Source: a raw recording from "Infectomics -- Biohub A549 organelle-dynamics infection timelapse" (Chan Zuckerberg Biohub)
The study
The archive films live A549 human lung adenocarcinoma cells carrying a fluorescent reporter, uninfected or infected with a flavivirus, on a combined label-free and light-sheet microscope. With this marker there are 45 dengue fields (five wells) and 9 uninfected fields (one well).

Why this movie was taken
It is one of many fields recorded to follow organelles and cell state during infection; nobody chose it for what it shows. Cells received dengue virus at MOI 5. Left panel: fluorescence, green = G3BP1 (cytosolic; gathers in stress granules), magenta = pAL40 (viral infection reporter). From general knowledge, not the record, such sensors are anchored in the endoplasmic reticulum and move into the nucleus once the viral protease cuts them. Right panel: label-free phase of the same field, one plane. 67 frames, 30 min apart, 5 to 38 h after infection (taking the archive's 'hours post perturbation' as the first frame); 0.227 µm per pixel. Fluorescence is a projection that may not span the cells' whole depth, shown with gamma 0.7 and fixed contrast; the brightest parts can saturate. Bleaching, drift and focus are uncorrected.

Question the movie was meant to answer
Do the distributions of the infection reporter and G3BP1, and the cells' shape and number, change over this period, and if so when and in which cells?

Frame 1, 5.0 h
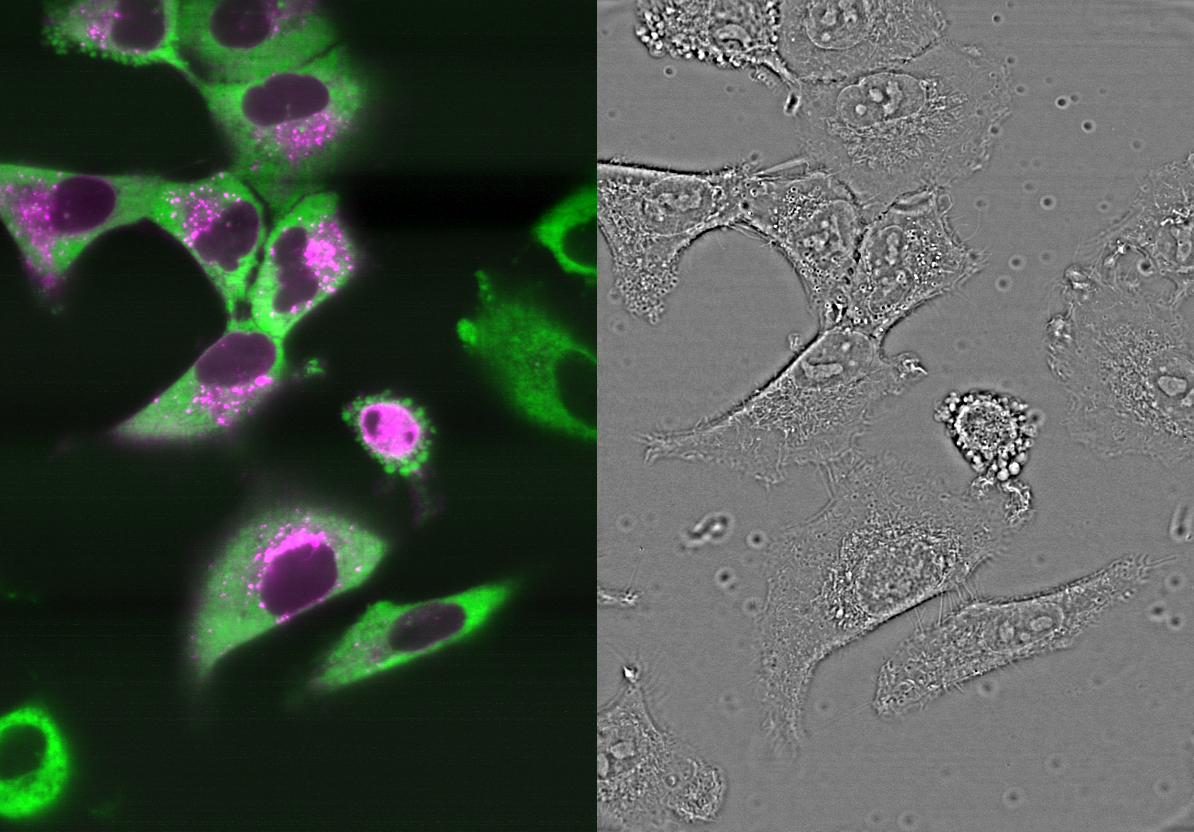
These A549 lung epithelial cells are at the start of a dengue infection. In general, dengue enters by endocytosis, and its RNA is translated at the ER into a polyprotein that the viral NS2B-NS3 protease helps cut. That same cleavage should free pAL40 to enter the nucleus. G3BP1 binds RNA and condenses with stalled mRNAs into stress granules when translation initiation is blocked, a response flaviviruses often suppress. The movie can therefore ask which cells acquire protease activity, whether granules form, and which cells survive.

At 5 h most cells look uncommitted. They are spread and attached, with intact nuclei and nucleoli in phase. G3BP1 is diffuse through the cytoplasm and excluded from nuclei, with no clear stress granules. In expressing cells pAL40 marks a thin nuclear rim and a faint cytoplasmic haze, as an uncut ER sensor should, plus coarser puncta that may be Golgi or lysosomes; nuclear interiors are no brighter than the cytoplasm beside them, so cleavage is not evident. Several cells show almost no pAL40, so they could be infected without reporting it.

One small, rounded, blebbing cell is very bright in pAL40. The signal fills its thick body around two voids that exclude both markers, with G3BP1 in the body and blebs, so it is probably cytoplasmic and the voids may be nucleus. It may be stressed or poorly attached; it is not evidence of early cleavage. Another cell at the cluster's edge blebs while its nucleus stays dim.

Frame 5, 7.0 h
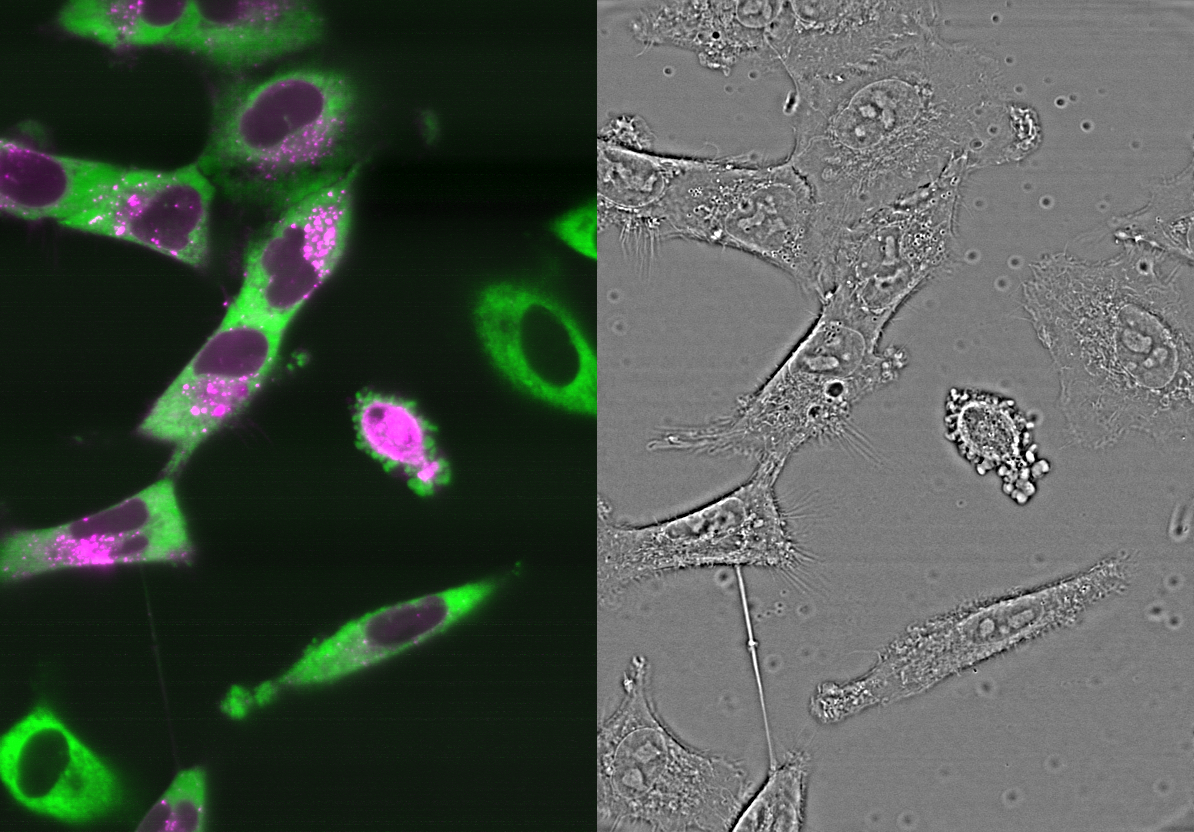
One cell completes most of a division, so at 7 h after infection the cell cycle is still running here. Between 5 and 5.5 h it rounds up, its nuclear outline disappears, and G3BP1 spreads throughout except over a central patch, probably the chromosomes. By 6 h two daughters have formed, each inheriting pAL40 puncta. They then respread and crawl apart, drawing their bridge into a thin strand with a bead that is probably the midbody, so abscission looks unfinished. Both nuclei have re-formed and exclude G3BP1; pAL40 inside stays dim, so mitotic mixing left no lasting nuclear signal and little cut reporter is yet available to import.

Elsewhere the elongated cell shifts its ruffles from one end to the other, as migrating cells do. The blebbing cell at the cluster's edge has flattened, so its blebbing was reversible. The small pAL40-bright cell keeps blebbing and retains G3BP1, which makes membrane rupture unlikely and its death uncertain. No cell gains strong nuclear pAL40 or forms clear stress granules.

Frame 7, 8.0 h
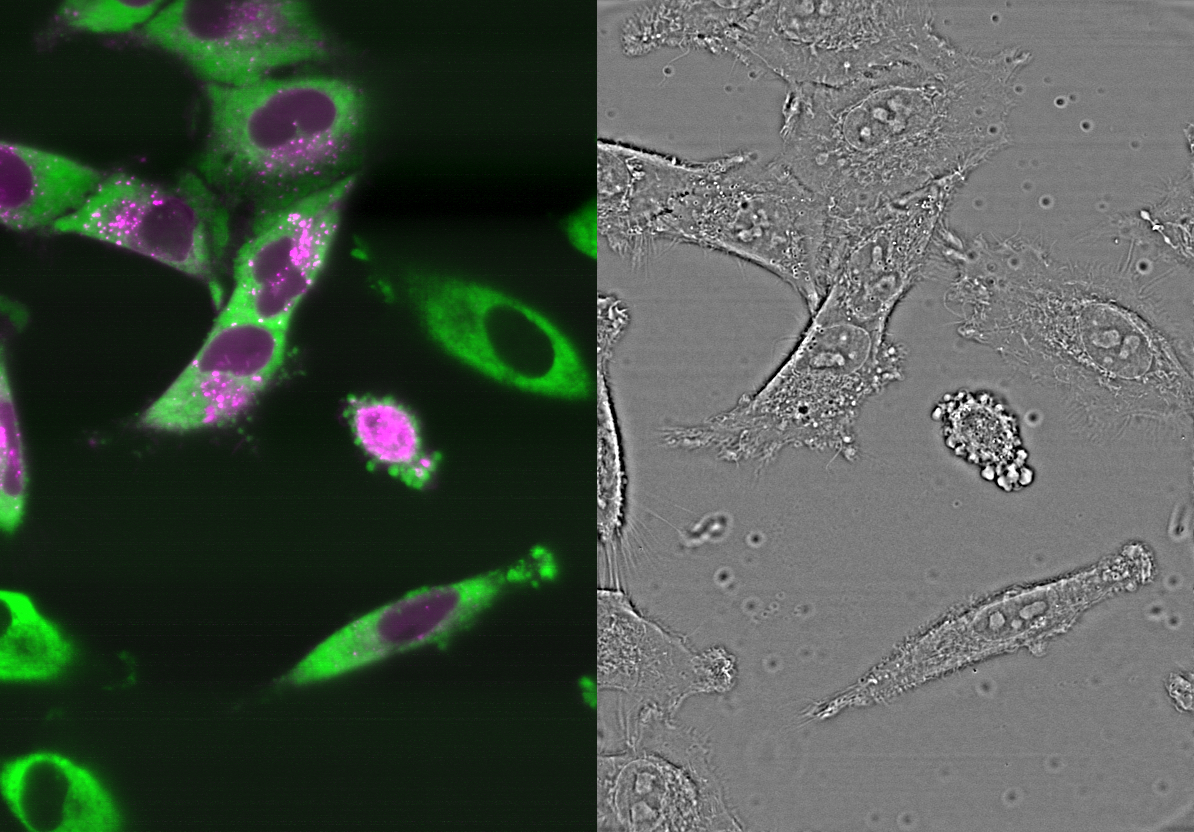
The daughter that kept its place beside the cluster now breaks contact and migrates away, showing that early-G1 cells here have full adhesion and motility. By 7.5 h its link to the cluster has thinned to a strand, and by 8 h it lies stretched along the field's edge with fine retraction fibres. The midbody bridge, still present at 7.5 h, is no longer visible, but its sister has left view, so abscission cannot be confirmed. At 7.5 h the daughter's nucleus appeared lobed or split, perhaps from uneven reassembly.

The cluster cell it left extends a ruffling margin, perhaps helped by freed space. The pAL40-poor cell elongates toward the cluster behind a ruffled front, and the elongated cell switches its ruffles back to the opposite end, so its polarity is unstable. Bright G3BP1 clumps there fit thick ruffles better than stress granules.

The elongated cell may show the first protease activity: its nuclear pAL40, level with the cytoplasm at 6.5 h, is about twice as bright by 8 h. Cluster nuclei remain near parity.

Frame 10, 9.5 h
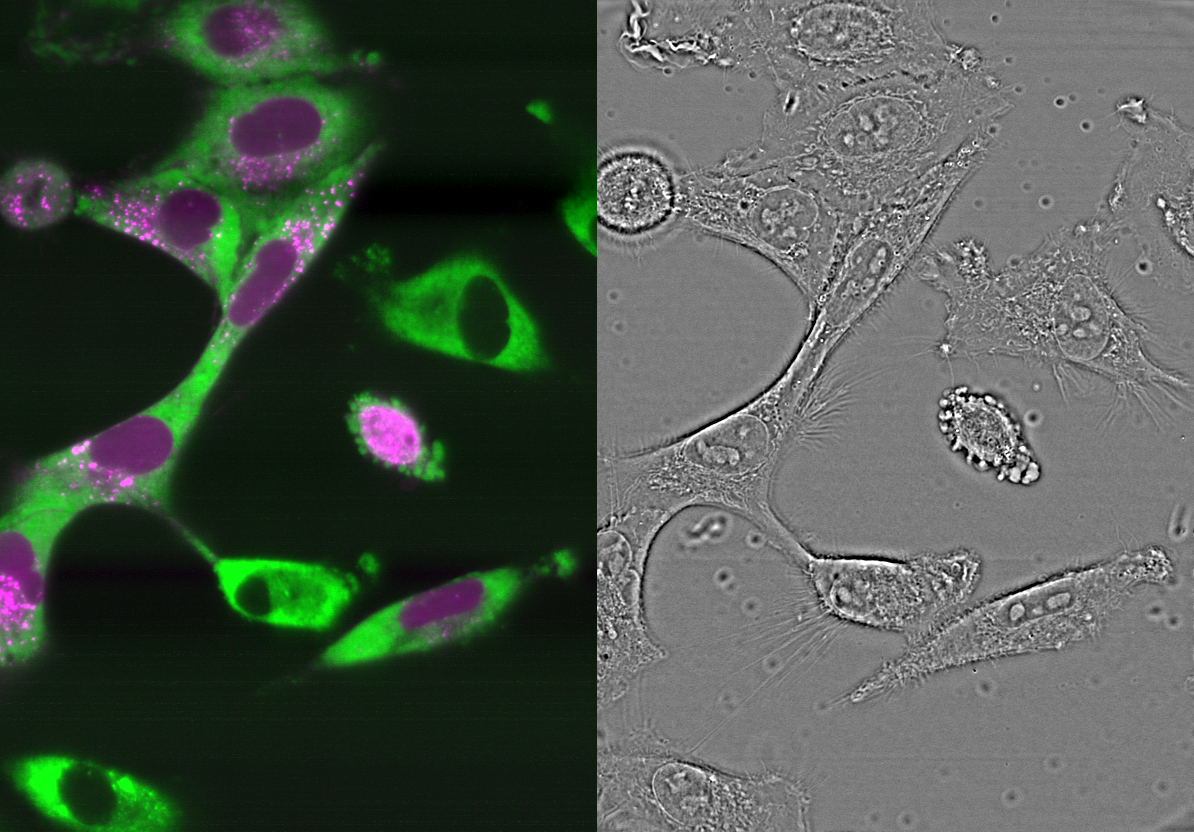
The cluster's edge is rebuilding contacts while another cell apparently enters mitosis. The lower cluster cell stretches toward the cell at the field's edge, probably the daughter that broke away, and they meet by 9 h. By 9.5 h its link to the cell behind has narrowed to a tense-looking bridge, so migration pulls on adhesions without breaking them. A G3BP1-bright, pAL40-poor cell crawls in from the same side behind a ruffled front, trailing retraction fibres. The cluster cell extends a ruffled lobe toward it at 9 h, and a thin strand joins them by 9.5 h.

Beside the cluster, a flat cell rounds between 9 and 9.5 h. Its smooth outline and an unlabelled curved patch, probably chromosomes, favour mitosis over death; its dim signal may reflect thickness beyond the imaged depth.

Bright G3BP1 patches in one cell near the field's lower edge could be thick cytoplasm or early condensates.

The elongated cell's nucleus now clearly fills with pAL40, reaching about four times its cytoplasm by 9.5 h as the nuclear rim and haze fade. This interphase cell has not divided here, so sensor cleavage explains it best. Cluster nuclei are only beginning to exceed their cytoplasm.

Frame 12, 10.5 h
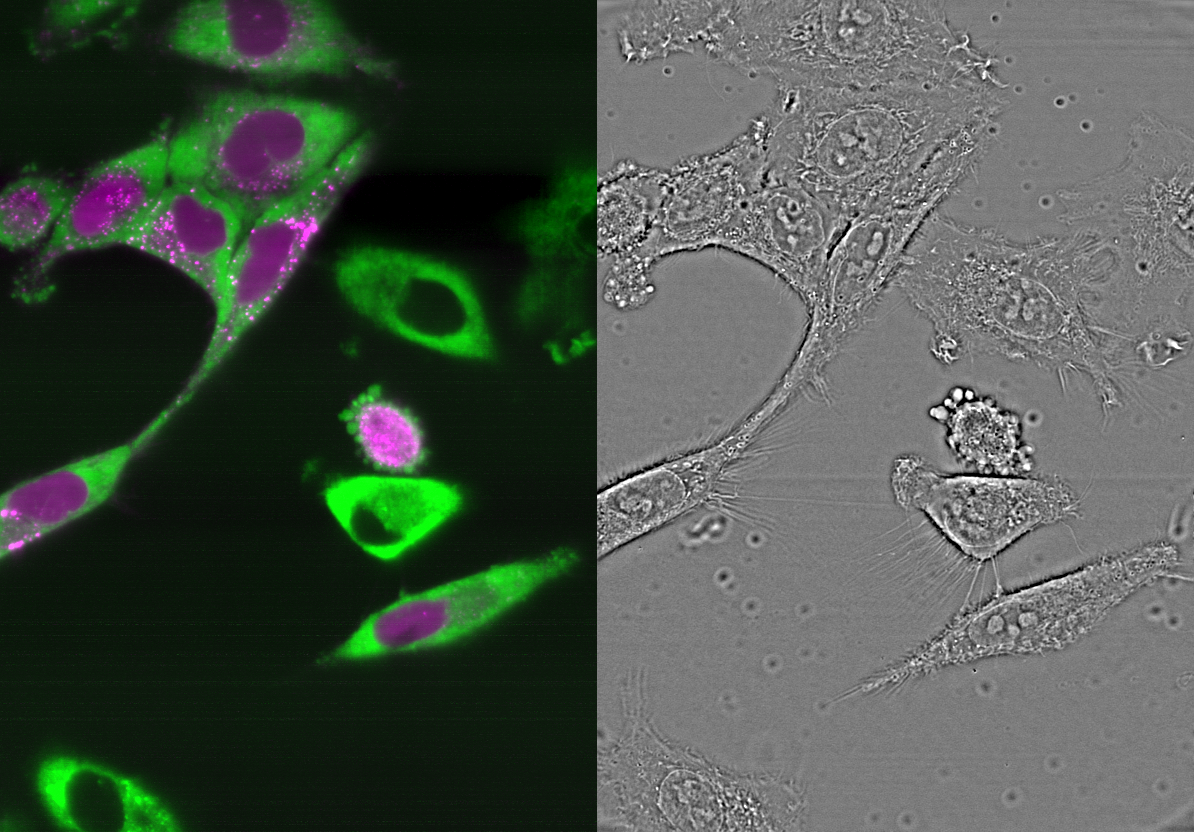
The rounded cell beside the cluster was in mitosis, and it completes most of its division within this hour. Two daughters lie side by side by 10 h, and by 10.5 h the inner one has flattened against the cluster while the outer stays rounder, with a blebbing or ruffled lobe nearby. Both re-formed nuclei exclude G3BP1 and show somewhat more pAL40 than most neighbours. Trapping during reassembly is an unlikely cause: daughters of the 6 h division re-formed dim nuclei, and so do daughters in uninfected fields of this experiment. Import of cut reporter fits better.

The undivided cluster cells support this, since their nuclei also begin to rise above the cytoplasm and their pAL40 nuclear rims become hard to see. Cleavage may therefore be starting in several cells at about 10 h.

The lower cluster cell pulls away from the group, drawing its bridge into a thin, still unbroken strand, and its edge neighbour leaves view. Its tether to the G3BP1-bright cell thins by 10 h and is gone by 10.5 h. That cell turns toward the blebbing cell, trailing retraction fibres, so the new contact was transient.

The blebbing cell still retains G3BP1, and no clear stress granules form.

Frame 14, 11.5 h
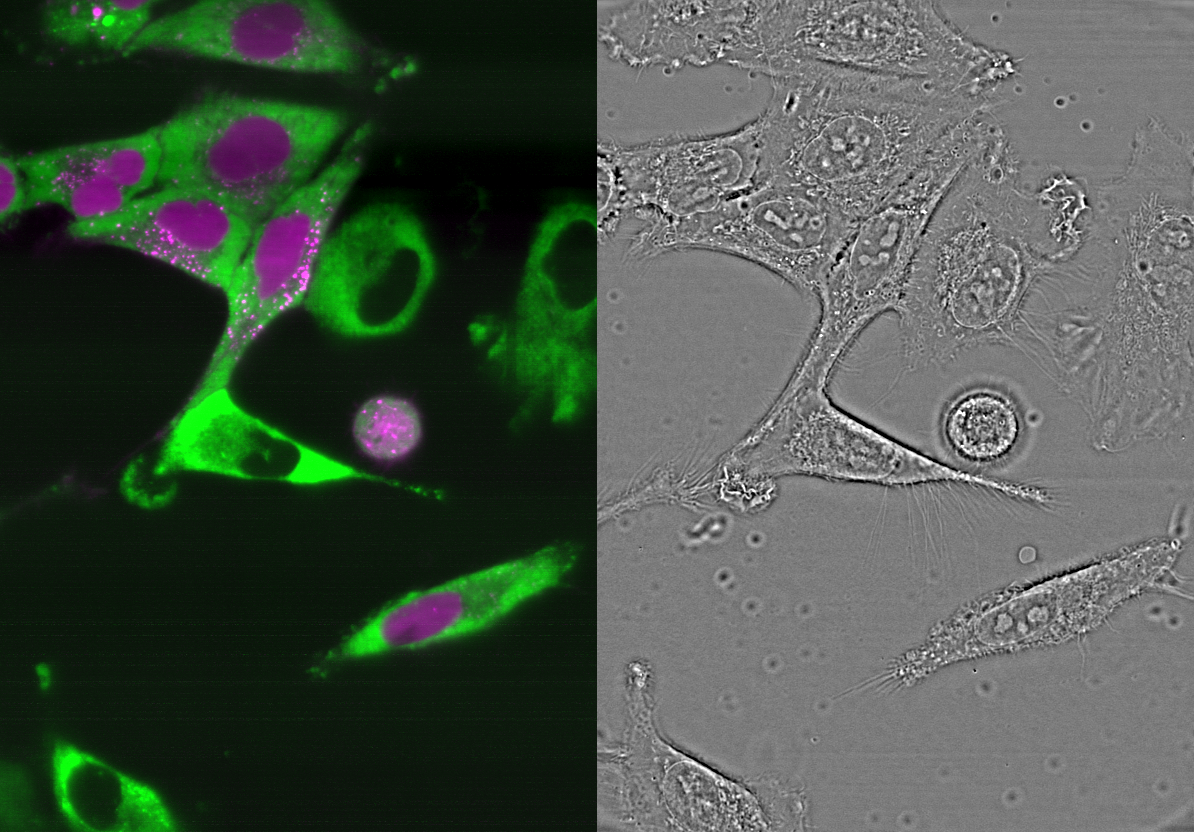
Reporter nuclei across the cluster now fill with pAL40, the clearest sign so far that viral protease is active. Between 10.5 and 11.5 h typical nuclei go from slightly above their cytoplasm to about three times it, in undivided cells as well as the new daughters, while uninfected fields of this experiment stay near or below parity. The inner daughter is now matched by its neighbours because theirs rose. Its nucleus appears as two touching bodies, perhaps from faulty segregation or reassembly.

The long-blebbing cell changes state: its blebs shrink, and by 11.5 h it is a smooth sphere in which pAL40 and G3BP1 overlap with no clear nuclear boundary. Its smooth rounding and retained G3BP1 fit mitosis, although no chromosome plate is resolved and death remains possible.

The G3BP1-bright cell leaves it, crawling behind a ruffled front to the cluster's lower process and stretching a thin tail with retraction fibres. The departing cell's tether thins by 11 h and is no longer traceable by 11.5 h; it probably broke or retracted. A pAL40-poor cell also presses against the cluster.

A partly visible cell at the field's upper edge blebs at 11 h, then flattens; its few bright, round G3BP1 bodies could be condensates or vesicles.

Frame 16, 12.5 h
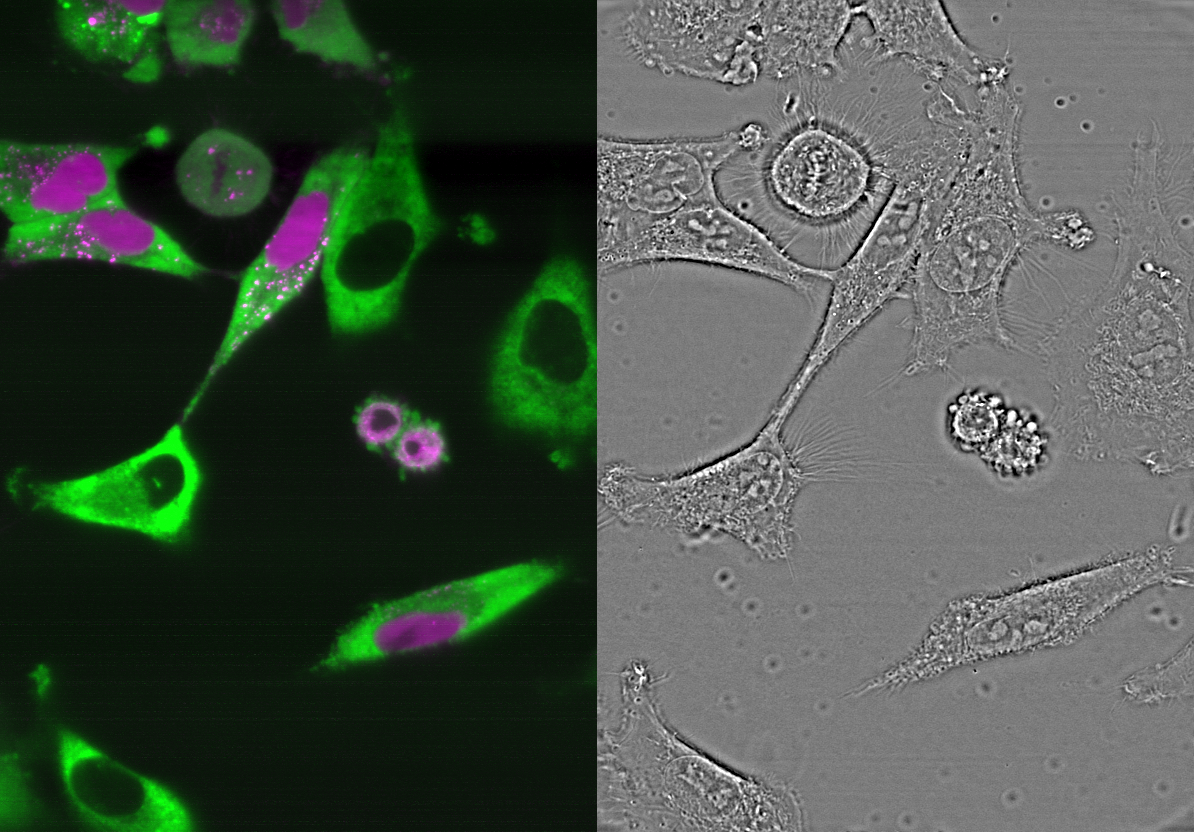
Mitosis dominates this hour, so cell-cycle progression still works 12.5 h into dengue exposure, even as interphase reporter nuclei continue to fill with pAL40. The long-blebbing cell was probably in mitosis when it became a smooth sphere. By 12 h it constricts into two lobes with blebs, and by 12.5 h two similar bodies lie side by side, although apoptotic fragmentation remains possible. Their pAL40 surrounds dark centres that also lack G3BP1, probably new nuclei, so this cell's bright signal is perinuclear and does not establish cleavage.

A cluster cell still has a nucleus at 12 h, then reaches metaphase by 12.5 h: it is rounded on radiating retraction fibres, and a chromosome plate excludes both markers. Loss of the nuclear envelope lets pAL40 mix with the cytoplasm, while its puncta persist. At the upper edge, a flat cell contracts at 12 h and is replaced by two nucleated cells, probably its daughters.

The G3BP1-bright cell retracts its tail and crawls away, stretching its cluster contact into a thin link. The inner daughter's nucleus remains bilobed. The elongated cell's nucleus is now over ten times its thin, faint cytoplasm. No clear stress granules form.

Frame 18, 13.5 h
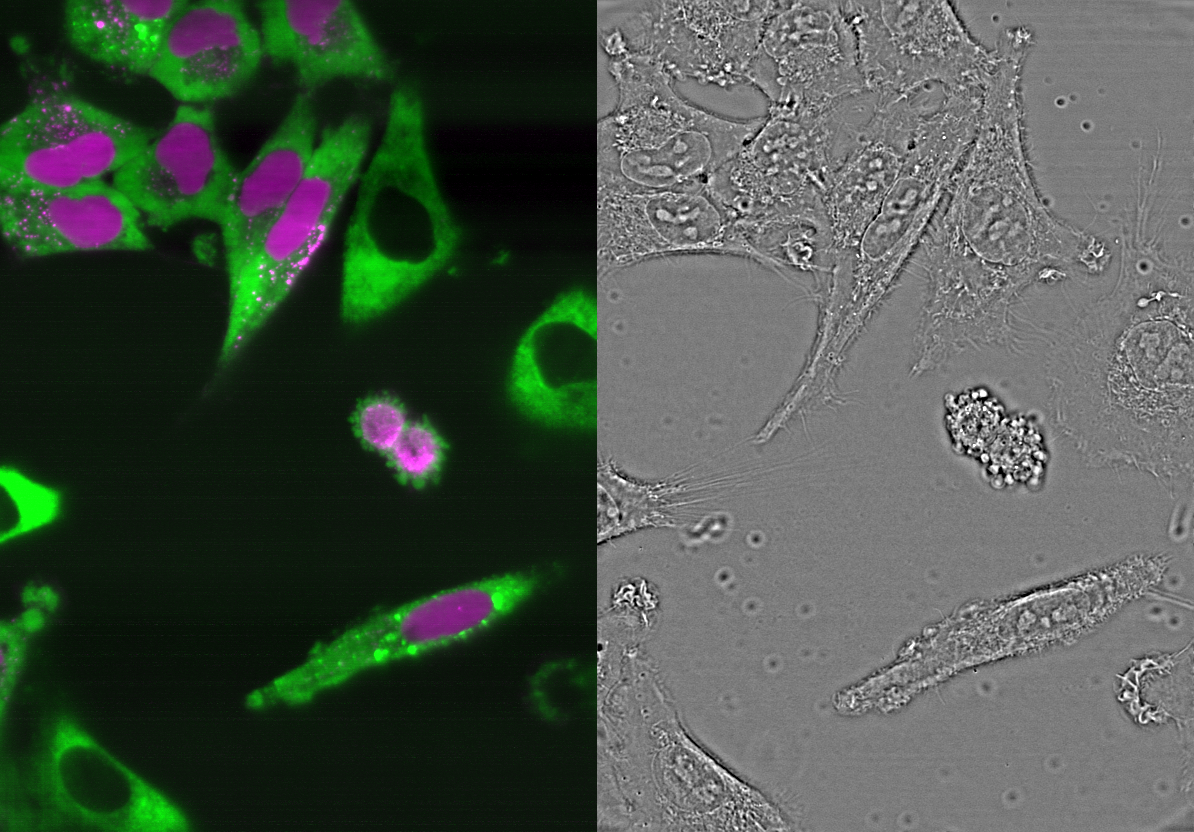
The metaphase cell finishes dividing quickly: by 13 h its two probable daughters have flattened into the cluster, one on either side of the gap, and by 13.5 h they are well spread. Their nuclei exclude G3BP1 and already concentrate pAL40, although it was mixed with cytoplasm at metaphase. The probable daughters at the upper edge also gain nuclear pAL40. Such rapid refilling shows a soluble, importable pool. In this experiment's uninfected fields, daughters re-form nuclei no brighter than their cytoplasm, so the pool is most likely already cut reporter, made before or during mitosis.

In the blebbing pair, pAL40 seems to fill the dark centres, either by nuclear import or because bright overlying cytoplasm hides them. Unlike other daughters, the pair stays round and blebbing, so stress or death remains possible.

The G3BP1-bright cell crawls away; its cluster link is a hair-thin strand at 13 h and gone by 13.5 h. The elongated cell broadens its former tail, and its G3BP1 gathers into bright patches, then several rounded bodies. These could be early stress granules, but ruffles or thick cytoplasm could also explain them.

